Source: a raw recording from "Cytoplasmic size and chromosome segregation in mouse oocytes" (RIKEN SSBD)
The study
The authors artificially halve or double the cytoplasm of mouse oocytes, film them alongside controls through meiosis I, and ask whether cytoplasmic size affects the spindle and the chromosomes.

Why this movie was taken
It is one of many raw recordings made for that comparison; the file name points to Figure 1C. Whether this oocyte was halved, doubled or a control was not recorded, nor was its stage at the first frame. It was not selected for what it shows. Left panel: confocal fluorescence, a maximum projection of 11 planes 4 µm apart, so depth is lost. The archive names no markers: green (EGFP channel) is probably spindle microtubules and magenta (mCherry channel) probably chromosomes, both inferred. Right panel: transmitted light, middle plane only. There are 200 frames about 5.04 min apart, from 0 to 1003 min of recording; 19 are missing and appear black. Scale 0.119 µm per pixel in the archive data, field 53 µm. Sudden jumps of the whole field are probably the microscope re-centring on the chromosomes. Images are smoothed, gamma 0.8, with one fixed contrast per channel, so a weak channel may show mostly background; bleaching is uncorrected.

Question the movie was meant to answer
How do the spindle and chromosomes behave over time in meiosis I, and does this differ with the amount of cytoplasm?

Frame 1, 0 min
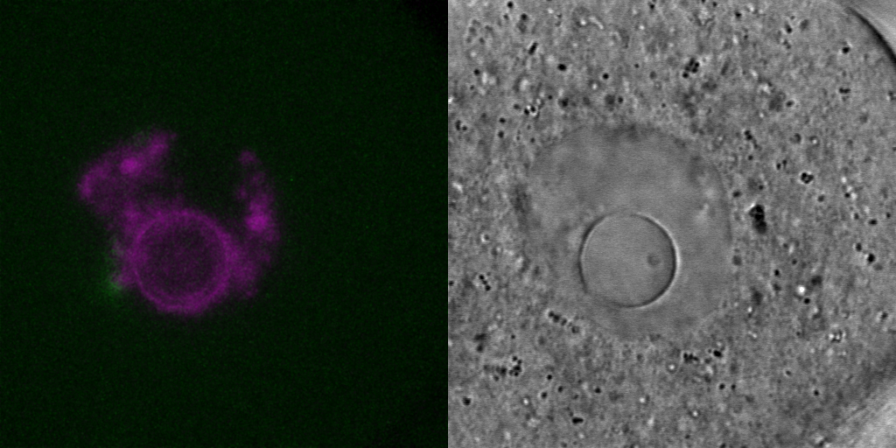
The oocyte is still arrested in prophase I, or has only just been released, because its nucleus, the germinal vesicle, is intact: transmitted light shows a smooth, organelle-free sphere about 25 µm wide with one large round nucleolus of about 11 µm, set in granular cytoplasm. The probable chromosome marker forms a closed rim around the nucleolus, with further clumps extending along the nuclear periphery. This resembles the "surrounded nucleolus" arrangement, which in other work marks fully grown, transcriptionally quiet oocytes competent to resume meiosis. The probable microtubule marker is nearly all diffuse, with no spindle; one faint focus beside the nucleus may be a microtubule-organizing centre.

Normally, rising Cdk1 activity breaks down the nuclear envelope, and the 20 bivalents condense and mix with cytoplasm. Mouse oocytes lack centrioles, so many organizing centres and chromatin-driven nucleation build a microtubule ball that becomes bipolar. The bivalents align over hours, the spindle moves to the cortex, and homologues separate as a small polar body forms.

The experiment asks whether cytoplasmic volume, which sets the supply of spindle components and dilutes nuclear factors and checkpoint signals, alters spindle size, alignment or segregation. This oocyte's volume class is unknown, so it alone cannot answer that.

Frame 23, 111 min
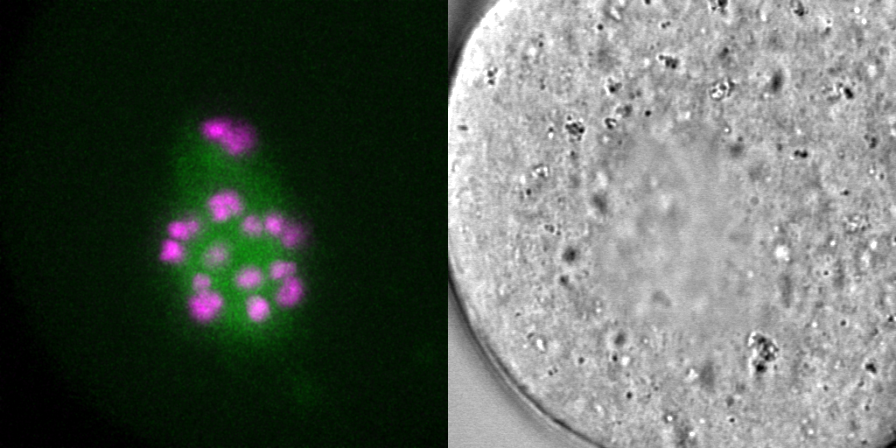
The oocyte has resumed meiosis and is in prometaphase I, with bivalents spread over a microtubule mass that has no clear bipolar shape yet. The nucleus still held its nucleolus at 25 min. By 30 min the nucleolus had gone and the chromatin around it had contracted into brighter strands, though a clear nuclear area remained; by 35 min its boundary was gone and the chromatin had drawn into a compact crescent. Envelope breakdown therefore fell between 25 and 35 min, probably driven by Cdk1, so the oocyte was already close to breakdown at the first frame.

By 55 min separate condensed chromosomes were resolving and the probable microtubule marker was rising among them, consistent with chromatin-driven nucleation plus organizing centres. By 76 min this mass filled the chromosome region and the bivalents had dispersed, and by 111 min most lie around its periphery. This resembles the prometaphase belt described in other mouse oocytes, though the projection hides depth. One chromosome cluster moved out on the tapered end of the mass, from about 6 µm from its nearest neighbours at 66 min to about 12 µm at 96 min, and is about 10 µm away at 111 min. It was probably carried outward by the expanding array and still awaits congression.

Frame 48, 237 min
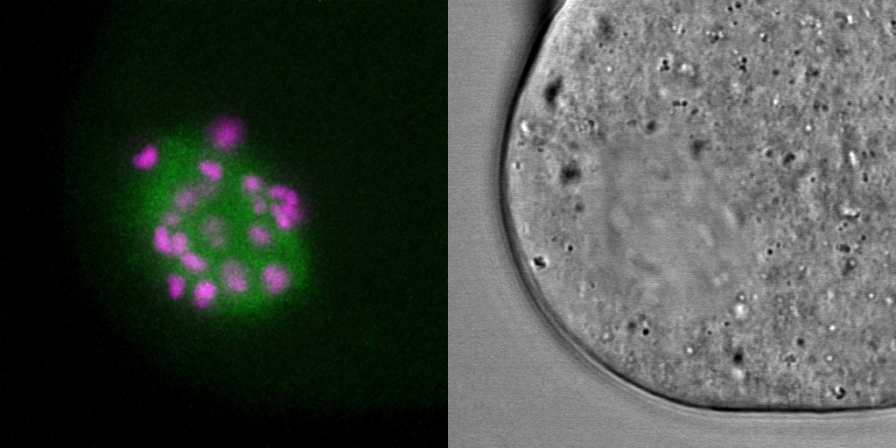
The oocyte remains in prometaphase I: about 200 minutes after envelope breakdown, it still has a broad microtubule ball rather than a clearly bipolar spindle. The isolated chromosome cluster rejoined the main group by about 126 min, as the tapered mass rounded up to about 20 µm across. This fits capture or pulling of the stragglers by the growing array.

From 151 to 197 min the bivalents stay mostly around its periphery, with a few projected over its centre, and change places without forming a plate. Probably kinetochore attachments are not yet stable, and chromokinesins push arms outward. Two chromosomes or small groups protrude from one side at 217 and 237 min, so congression is incomplete.

The mass is moving toward the nearest cortex, quickly at first and then slowly: its centre lies about 22 µm from it at 116 min, 18 µm at 146 min and 16 µm at 237 min. This suggests migration of the whole array from the oocyte interior, although flattening or rolling of the oocyte could contribute and depth is not measured. Bipolarity often takes several hours in other mouse oocytes, so this is not clearly a delay.

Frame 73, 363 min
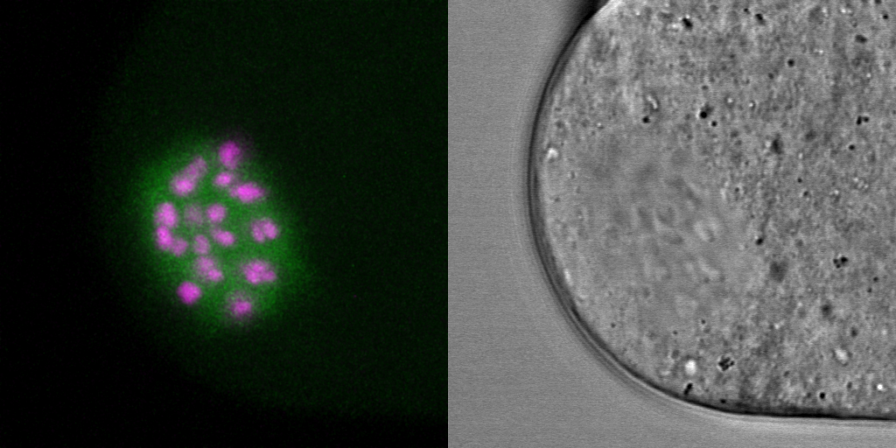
The oocyte is still in prometaphase I, but its microtubule ball has probably become bipolar. The two chromosomes or groups protruding at 237 min were back at its margin by 257 min, when most bivalents formed a ring-like outline with a few inside. The probable microtubule marker then came to extend beyond the chromosomes on two opposite sides, by about 3 µm at 312 min and 4 µm at 323 min, and many bivalents were elongated along that same axis through 343 min; transmitted light shows matching oblique streaks. This is what biorientation predicts, with homologous kinetochores pulled toward opposite poles and chiasmata resisting. The axis lies nearly parallel to the nearest cortex.

At 363 min the common orientation is less obvious, and the bivalents still fill a broad zone of about 15 by 21 µm rather than a tight plate. Congression may be incomplete, or a tilted spindle may widen the plate in projection. No homologues separate, consistent with cohesion still holding. The spindle centre lies about 13 µm from the nearest cortex, some 3 µm nearer than at 237 min, so slow migration probably continues, although oocyte rotation could contribute.

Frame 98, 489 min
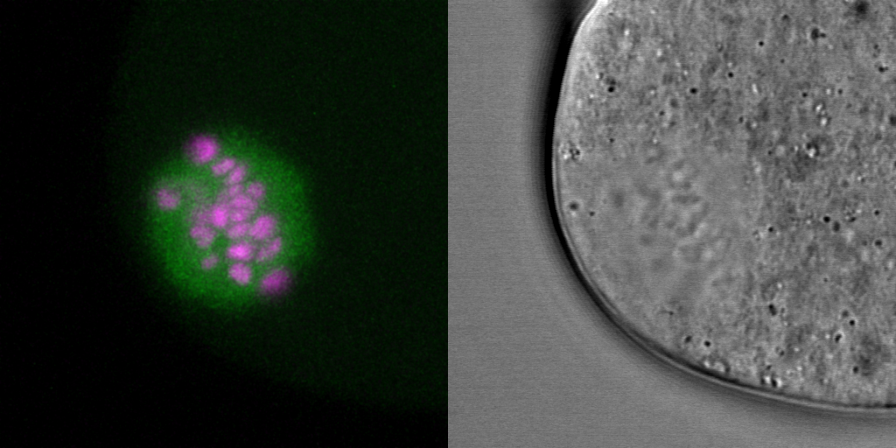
The oocyte now probably has a bipolar metaphase I spindle with a loose plate. At 489 min most bivalents form a band about 18 µm long and 6-7 µm wide, with the probable microtubule marker extending well beyond it on both sides, one facing the nearest cortex. The bivalents stayed scattered until at least 449 min, and most of the gathering appeared between 469 and 489 min. That abruptness fits either late congression or a tilted spindle rotating so its plate is seen more edge-on; the projection cannot separate these.

At 423 min about 20 compact bodies resolved, matching the expected 20 bivalents and giving no sign of homologue separation. One still lies about 6 µm off the band on the cortex side, and a few sit loosely at its ends. An unaligned bivalent may help sustain checkpoint signalling, although mouse oocytes can tolerate some misalignment.

The array looked rounder from 403 to 469 min than it did around 323-378 min. The spindle may have been tipped toward an end-on view or may have lost its bipolar shape for a time. Its pole-to-pole axis at 489 min lies at a steep angle to that of 323-343 min, so it has probably turned. Approach to the cortex has almost stopped, with the spindle centre still about 12.5-13 µm away.

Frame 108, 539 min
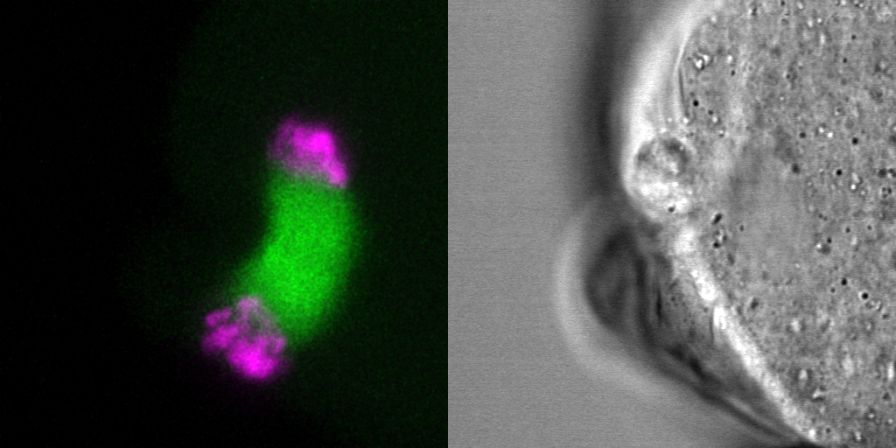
The oocyte has entered anaphase I and is extruding its first polar body, roughly 8 hours after envelope breakdown. The bivalents looked scattered at 499-504 min, but at 509 min they form a band again, many stretched along the spindle axis, with the probable microtubule marker on both sides. Such alternation favours a turning, already bi-oriented spindle over late congression. By 519 min the spindle is a longer oval and its chromosomes resolve as many smaller bodies, so homologues may be starting to part. By 524 min they form two sets about 14 µm apart, then 20 µm at 529 and 23 µm at 539 min. Separase cleavage of arm cohesin probably released them after APC/C activation. No obvious laggards appear.

Anaphase begins side-on: at 519-524 min the spindle lies nearly parallel to the cortex, its centre about 10 µm beneath it. At 524 min the cortex notches opposite the spindle's middle, with a bulge beside each set. By 539 min one set lies in a protrusion and the curved spindle leads back to the other inside, so the spindle has probably swung toward perpendicular. In other mouse oocytes, non-perpendicular meiosis I spindles have midzones close to the cortex and furrow about 10 min early [PMC6168559], and a similar notch-then-rotate sequence occurs in anaphase II [PMC8448345]. The marker concentrates between the sets, probably as a bundled central spindle. Closure is not demonstrated.

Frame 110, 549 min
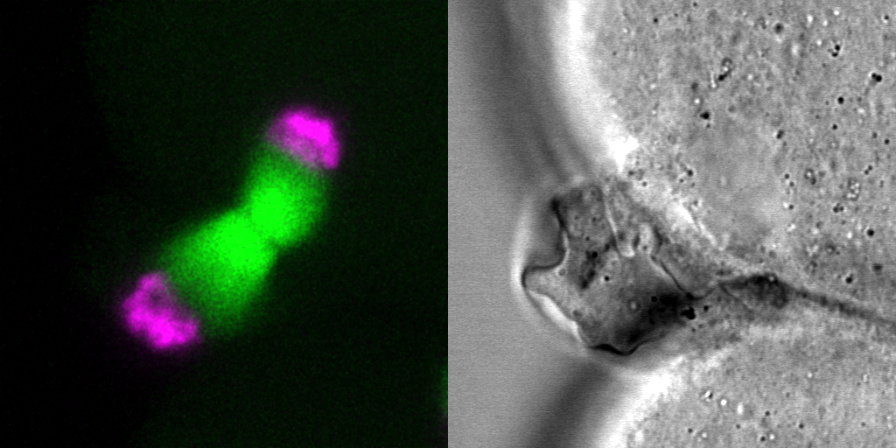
The oocyte is carrying polar body extrusion into cytokinesis: a contractile furrow is probably cinching the central spindle into a midbody precursor. The probable microtubule array was about 9-10 µm wide at 539 min; a shallow notch appears at 544 min, and by 549 min its waist is roughly 5 µm. The marker has brightened on both sides of the waist, consistent with bundling, while a narrow dimmer line crosses it. That line may be the antiparallel overlap, from which some microtubule markers are excluded.

The homologue sets moved from about 23 to 26 and then 27 µm apart, so anaphase separation is slowing. Both sets look compact, with no evident laggard or bridge, and the curved spindle has straightened.

The outer set overlies a small, crumpled body, probably the polar body, though the projection leaves this uncertain. A second granular mass has come into view beside it, perhaps a neighbouring oocyte. The array remains continuous through the waist, so abscission has not been shown.

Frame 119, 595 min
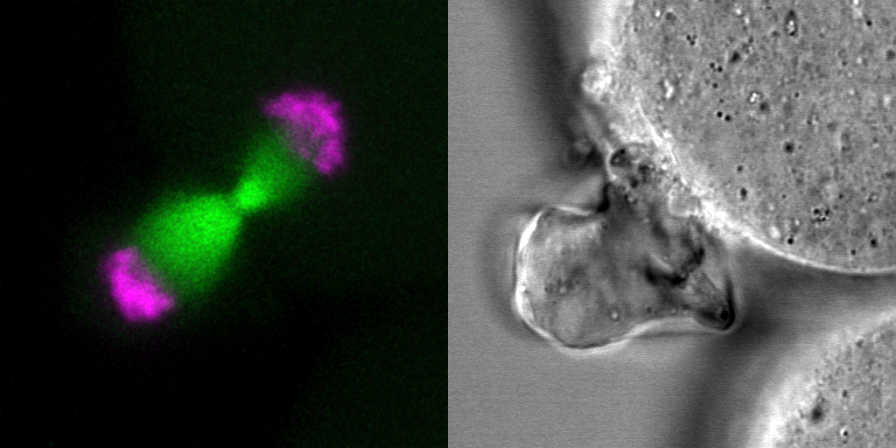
The oocyte is completing cytokinesis while its homologue sets stay about 27-28 µm apart, so anaphase elongation has ended and continued ingression now reshapes the array. The waist narrows from roughly 5 to 2 µm, and the dimmer line recurs across it at 554 and 575-585 min, supporting a midbody-like overlap zone. The narrow waist sits at the oocyte margin, and the outer set stays within the folded, changing body just outside it, which strengthens the polar-body interpretation. The array still appears continuous, so abscission is not shown.

The two sides now diverge. The array's oocyte side narrows and dims, while the polar-body side stays broad. Between 575 and 595 min, the oocyte's chromosomes loosen from a compact bar into a cup about 12 µm wide, whereas the outer set stays compact. They may be dispersing toward meiosis II as anaphase microtubules disassemble, but tilt could contribute.

The second granular mass is probably a neighbouring oocyte, since both markers appear in it at 554 min.

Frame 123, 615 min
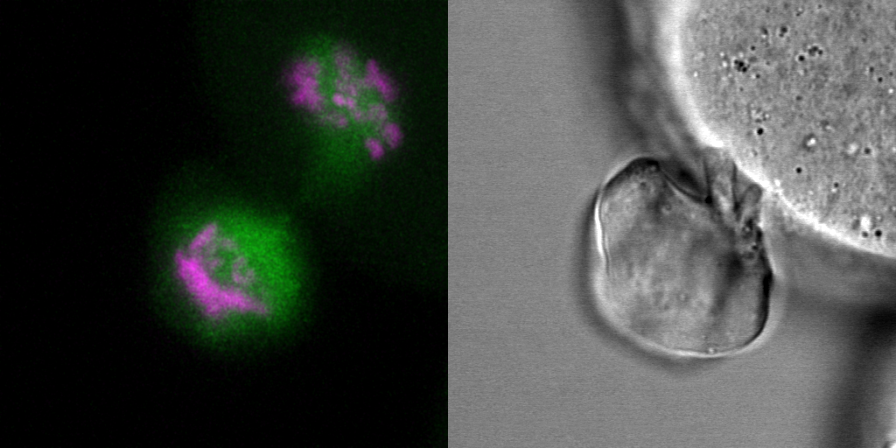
The oocyte is moving from anaphase I into meiosis II: its chromosomes scatter while the central-spindle link is lost. Its cup of chromosomes opens at 600 min into separate bodies by 605 min, then spreads about 15 µm across by 615 min, too progressive for tilt alone. They stay condensed, with no nucleus forming, as expected when Cdk1 rises again without an interphase. The probable microtubule marker dims in the cone toward the waist but appears among the chromosomes at 615 min, probably the start of meiosis II spindle assembly.

The waist thins to a faint point by 610 min and is not discernible at 615 min, consistent with midbody disassembly; membrane abscission remains unproven.

The polar body follows a different course. Its array collapses into a rounded haze, and its chromosomes, compact until 595 min, loosen into a curved band with strands. Its lobed outline rounds up, most clearly between 610 and 615 min, probably as cortical actomyosin contractions relax.

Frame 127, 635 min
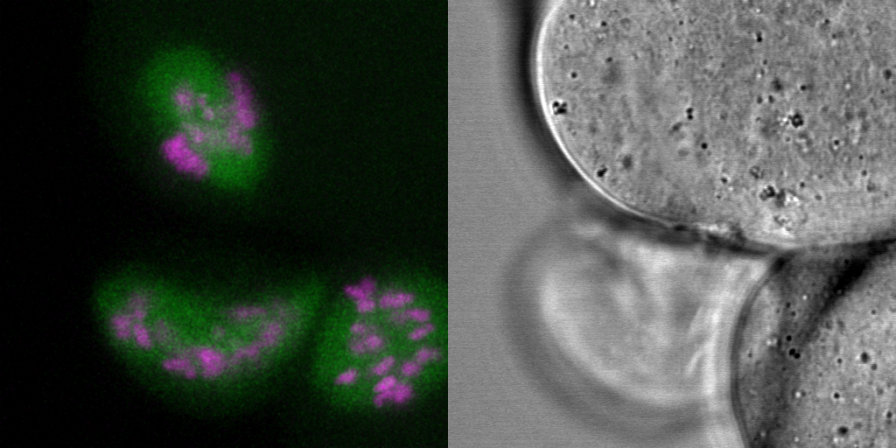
The oocyte is assembling a meiosis II spindle directly around its still-condensed chromosomes, as expected when Cdk1 activity returns without an interphase nucleus. Between 615 and 625 min the probable microtubule marker concentrates from a faint haze into an elongated mass among the chromosomes. By 635 min it is roughly 18 by 12 µm and extends past them at two opposite ends. This may be early bipolarity, though chromosomes shift between frames and form two uneven clusters joined by fainter bodies, not a plate.

The polar-body chromosomes also separate further, from a compact band to an arc about 20 µm wide, with diffuse marker and no nucleus or organised spindle. The polar body broadens to about 27 µm while pressed against the oocyte, so contact may spread its chromosomes passively. No microtubule link to the oocyte reappears.

The neighbouring cell now shows many separate condensed chromosomes in its own marker-rich region, so it is also in meiosis, at an uncertain stage.

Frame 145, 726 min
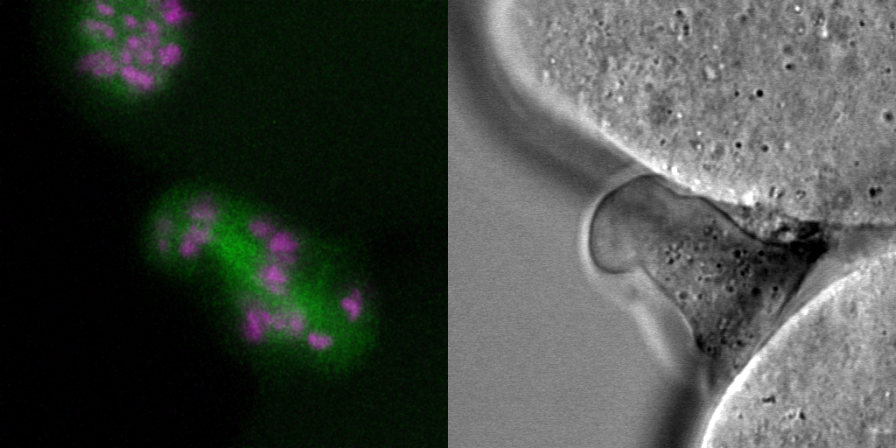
The oocyte has organised a bipolar meiosis II spindle within about an hour, much faster than in meiosis I. Its chromosomes gather by 665 min, and at 680 min they form a band about 15 by 6 µm with the probable microtubule marker on both sides. They look scattered again from 696 min. As in meiosis I, a tilting spindle seen more end-on probably explains this, though loss of alignment is possible. No sister chromatids visibly separate, as expected if the oocyte is arresting at metaphase II under Emi2.

The polar body is actively changing shape in the cleft between the two oocytes. At 650-680 min a chromosome lies in a narrow extension about 14 µm from the others; the extension shortens by 696 min and merges by 711 min. Clear lobes at 696 and 726 min suggest blebbing. Its chromosomes remain condensed but disordered. By 726 min the marker brightens in an elongated zone among them, perhaps microtubule assembly without proper alignment, although local thickness could contribute.

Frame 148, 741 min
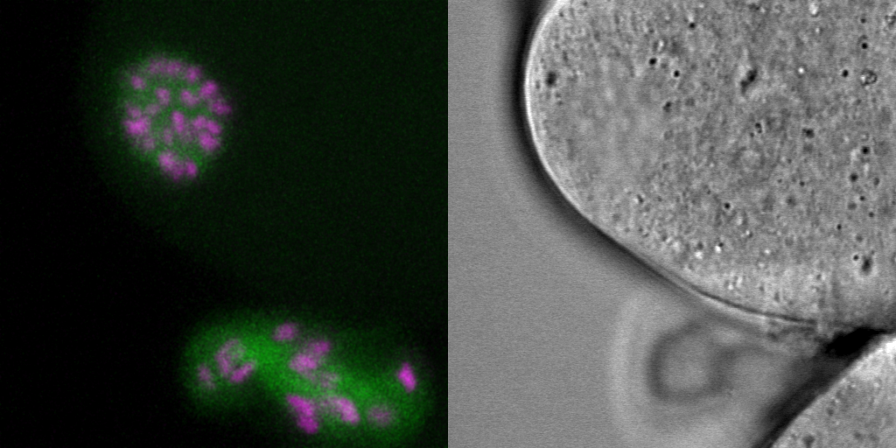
The oocyte is holding its meiosis II chromosomes steady, and its spindle now looks like a metaphase plate seen nearly end-on. Roughly 20 condensed bodies, close to the 20 dyads expected, fill a disc about 13 by 15 µm. That width matches the 15 µm length of the band at 680 min, and the probable microtubule marker barely extends past the disc's rim, with no pole projecting sideways. This strengthens the tilt interpretation over loss of alignment, although a rounded spindle with scattered chromosomes could look similar in projection. No sister sets part, which remains consistent with metaphase II arrest. The disc overlies the oocyte about 5 µm inside the outline in transmitted light.

The polar body is pivoting in the cleft: its chromosomes and elongated marker zone turn together by about 20° between 726 and 741 min, while the line from the oocyte's spindle to it turns only about 3°. It is therefore moving relative to the oocyte, perhaps pushed by its own cortical contractions or by the neighbouring cell. The chromosomes stay condensed and disordered around the zone, so that zone is not a momentary thickening, yet no bipolar spindle or plate forms. The blurring of its lobe at 731 and 741 min comes from a focus shift.

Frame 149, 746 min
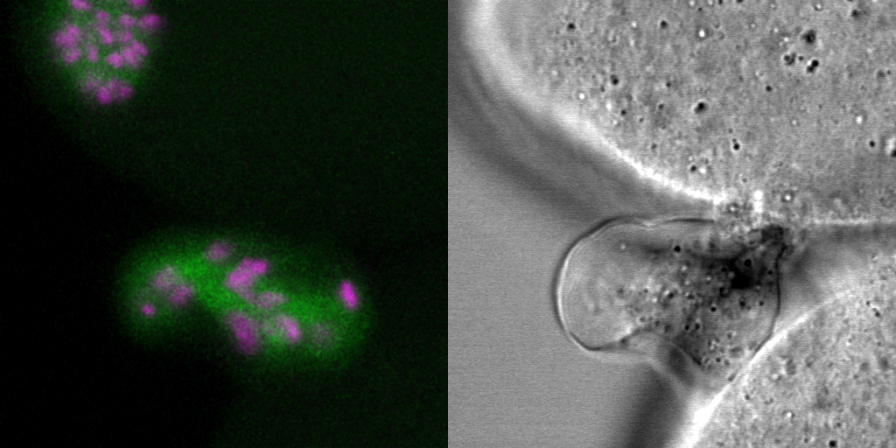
The oocyte and its polar body continue as before over these five minutes. The oocyte's dyads keep nearly the same relative positions in the part of the disc still in view, with no sister separation, again consistent with metaphase II arrest. Its upper edge is now cut off by the field, so alignment cannot be judged further.

A focus shift shows the polar body's structure sharply: a smooth, organelle-poor lobe about 13 µm across bulges into free space, while a granule-rich part is wedged between the two oocytes. The lobe's stable overall contour, and the chromosomes and probable microtubule marker overlying it, suggest a larger, persistent protrusion rather than a brief, empty bleb. Weak or uneven cortical tension may let cytoplasm flow in while organelles lag behind.

The polar body's chromosomes stay condensed and barely rearrange, and the elongated zone of marker persists without making a plate. Its shape probably constrains how they are spread.

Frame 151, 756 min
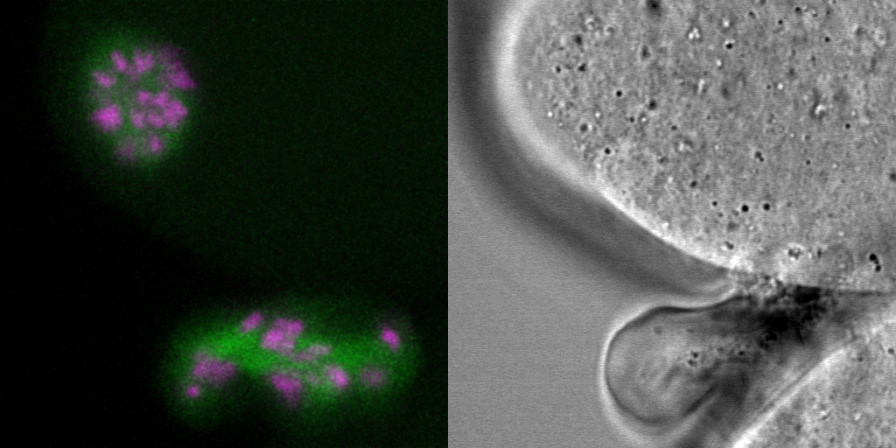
The oocyte continues to hold its meiosis II chromosomes without dividing. Its disc of dyads, fully in view again, measures about 12-13 by 14 µm, with the probable microtubule marker forming only a modest halo around it. Several dyads shift or overlap differently between 751 and 756 min, forming a tighter group on one side, but none separate into two sets. This still fits a metaphase II plate seen nearly end-on, held by Emi2. The jostling could be small chromosome oscillations or a slight spindle tilt.

The polar body pivots by a further 13° or so relative to the field, about 9° of it by 751 min, yet its chromosomes keep their order and spacing. They therefore move with the cell body and are not visibly being sorted by a spindle. The marker zone still bends around the cleft beside the lobe, supporting confinement by cell shape. The lobe remains about 13 µm across, strengthening the case against a brief bleb.

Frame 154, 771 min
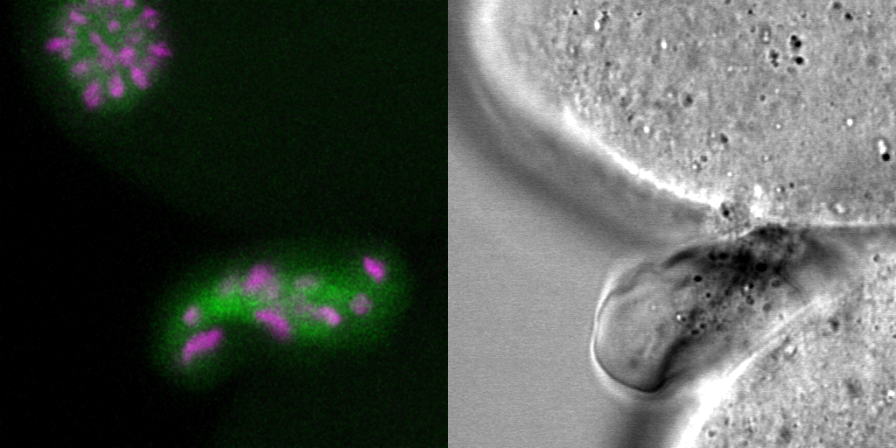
The oocyte now shows its meiosis II dyads as an open rosette, the clearest support so far for a metaphase plate seen end-on. The tighter group at 756 min loosens by 761, and by 766-771 min outer dyads ring a smaller central set, several pointing outward like spokes, with the probable microtubule marker filling the gaps. The regrouping was therefore transient, probably from oscillation or slight tilt. The disc widens from about 12-13 to 14-15 µm, which a more exactly end-on view could explain. No sisters part, consistent with continued metaphase II arrest, although the field cuts off one edge at 771 min.

The polar body pivots another 12° or so in the cleft between 756 and 771 min, again carrying its chromosomes and bent marker zone with it, and no plate forms. Local rearrangements are confined mainly to the lobe, where one chromosome body separates from its neighbours by 766 min while others come together or overlap as an elongated body. The lobe's oocyte-facing edge wrinkles between 761 and 771 min, suggesting continued cortical remodelling, though focus also changes; granules still lag behind its smooth tip.

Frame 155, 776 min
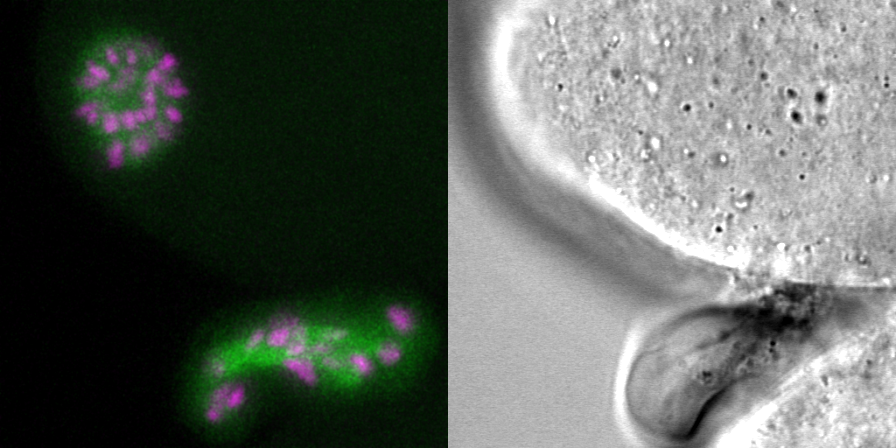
The oocyte keeps its meiosis II dyads in the same rosette, now fully in view, so the end-on metaphase plate persists. It measures about 13 by 14-15 µm. Outer dyads still surround a smaller central set, which now lies in a curved row to one side of a marker-rich gap, so the inner dyads have shifted slightly or overlap differently. Sisters do not form two sets, which still fits metaphase II arrest.

The polar body changes mainly at its lobe. The elongated chromosome body noted there at 771 min resolves into two adjoining pieces, while a nearby body dims; rotation or movement in depth could explain both, so this is not evidence of segregation. The other chromosomes keep their order along the bent marker zone. Lengthwise folds now cross the lobe, and a few granules appear nearer its tip, perhaps as cytoplasm and organelles flow in. The focal plane also differs, so neither change is certain.

